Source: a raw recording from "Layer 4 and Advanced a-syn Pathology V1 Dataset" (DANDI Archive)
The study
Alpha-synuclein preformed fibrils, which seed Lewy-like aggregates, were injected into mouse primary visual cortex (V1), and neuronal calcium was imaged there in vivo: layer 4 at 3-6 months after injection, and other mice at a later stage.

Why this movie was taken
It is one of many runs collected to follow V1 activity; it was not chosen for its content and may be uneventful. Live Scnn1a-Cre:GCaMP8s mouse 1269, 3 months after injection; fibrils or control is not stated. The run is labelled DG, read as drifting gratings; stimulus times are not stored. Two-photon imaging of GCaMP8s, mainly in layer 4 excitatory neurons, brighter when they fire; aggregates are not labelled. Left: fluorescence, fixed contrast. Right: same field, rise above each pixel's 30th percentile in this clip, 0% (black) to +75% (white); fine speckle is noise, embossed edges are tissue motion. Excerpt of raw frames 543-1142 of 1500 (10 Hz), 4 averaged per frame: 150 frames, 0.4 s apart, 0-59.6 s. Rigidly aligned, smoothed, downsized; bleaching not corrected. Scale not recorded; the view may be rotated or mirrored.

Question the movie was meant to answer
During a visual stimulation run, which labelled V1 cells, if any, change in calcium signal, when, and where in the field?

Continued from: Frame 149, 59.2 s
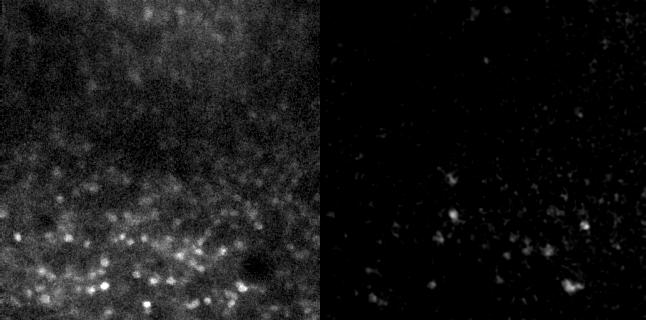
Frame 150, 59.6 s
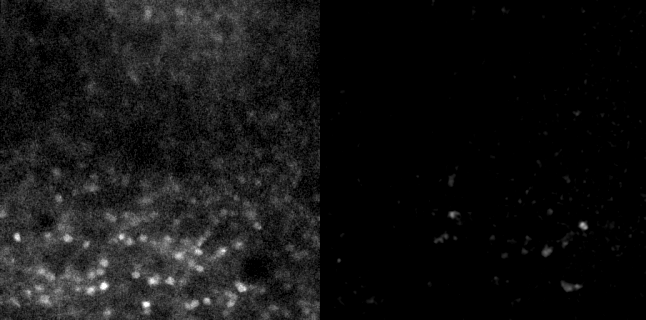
The soma just above the presumed vessel probably keeps firing as the clip ends, because it holds nearly the same calcium level while the background falls further across the whole field. The soma up-left of the vessel also remains raised, though less clearly. The top-of-band soma and the one just below the vessel weaken, and a small rise low in the band, toward the left, nearly disappears. Slower spiking and calcium clearance could explain these losses. However, the remaining signal of the soma below the vessel is now a crescent, which suggests slight tissue motion or a focus shift, and the continuing field-wide drop exaggerates the fading.

Over the minute, somatic activity was sparse and staggered, with small sets of cells mainly in the dense band and a few in the upper field, some active in repeated bouts. Beneath it, the whole field rose and fell with a period of 4.0 s, by about 10% from trough to peak on average. Two grating runs from other mice share this period; a spontaneous run from this mouse has drops of similar size without it. A population-wide neuropil response paced by gratings is therefore likely, but a shared gain change is not excluded. Without stimulus times or treatment, neither single-cell tuning nor an alpha-synuclein effect can be assigned.

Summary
Layer 4 excitatory neurons receive visual thalamic input and pass it on to neighbouring cells and layer 2/3. Spiking admits calcium, so GCaMP8s brightens; rises lasting seconds suggest repeated spiking. Over the minute, small sets of somata took turns while most stayed near baseline. The lower-cluster pair and lower-edge cell dominated until about 18 s, with upper-edge cells from about 9.6 s and a vessel-side soma near 12.8 s. Two left-band somata were strongest at 23.6-25.2 s, when about a dozen scattered cells were raised together. A touching pair near the lower edge fired around 28-30 s, 31-36 s and 37-45 s, and a soma above the left band at 33.6-34.8 s and 38-44 s. Firing then passed through left-band (45-49 s), low-left (52-53 s), corner (54-56 s) and top-of-band and vessel-side cells (55-59 s). The whole field also rose and fell together every 4.0 s, by about 10% on average, with deep lows near 0, 3.6, 7.6, 15.6, 35, 44, 47, 51 and 59 s. This was probably neuropil activity paced by the gratings.

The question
The movie answers this partly. It shows which cells changed, where and when: mostly somata in the dense band, plus a few in the upper field. At 12.8 s the lower-cluster pair, lower-edge cell, vessel-side soma and upper-edge cells are raised together. At 28.8 s the touching pair stands out, and at 42.8 s that pair and the soma above the left band do. At 59.6 s only a few somata, mainly near the vessel, remain. Stimulus times are missing, but the 4.0 s rhythm of the whole field suggests a population response to repeated gratings. Whether single cells are grating-driven is not answered: their onsets were staggered and many bouts outlasted one cycle. Without treatment or a comparison group, no alpha-synuclein effect can be judged. Weak or crescent-shaped rises may reflect movement.

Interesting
1. The 4.0 s field-wide rhythm kept the same phase in both halves of the clip. It recurs in grating runs from two other mice, is weak in this mouse's other grating run, and is absent in its spontaneous run, where drops are as large but irregular. The change scales with local fluorescence and leaves the somata sharp, which argues against stray light and defocus. Confidence in the rhythm is high; confidence that it is stimulus-driven neuropil is moderate, because a shared gain change is not excluded. Stimulus timestamps, or an inert red fluorophore in the same field, would test it.

2. The touching pair and the distant soma above the left band were both active at 34.0 s, weak at 36.8 s, active again at 39-43 s and partly raised together at 45.6 s. Their traces correlate at 0.70, above all time-shifted controls. This could reflect shared tuning or an ensemble. Confidence is moderate: the pair fired without that soma at 28.8 s, and field-wide lows add to the correlation. Test it over the full run, with and without gratings.

3. The lower-cluster pair was active together at 12.8 s, but only the upper cell was strong at 16.8-18.4 s. Partly overlapping tuning or inputs could explain this. The uncoupling is fairly certain, its cause is not. Neuropil-corrected traces and tuning curves would test it.

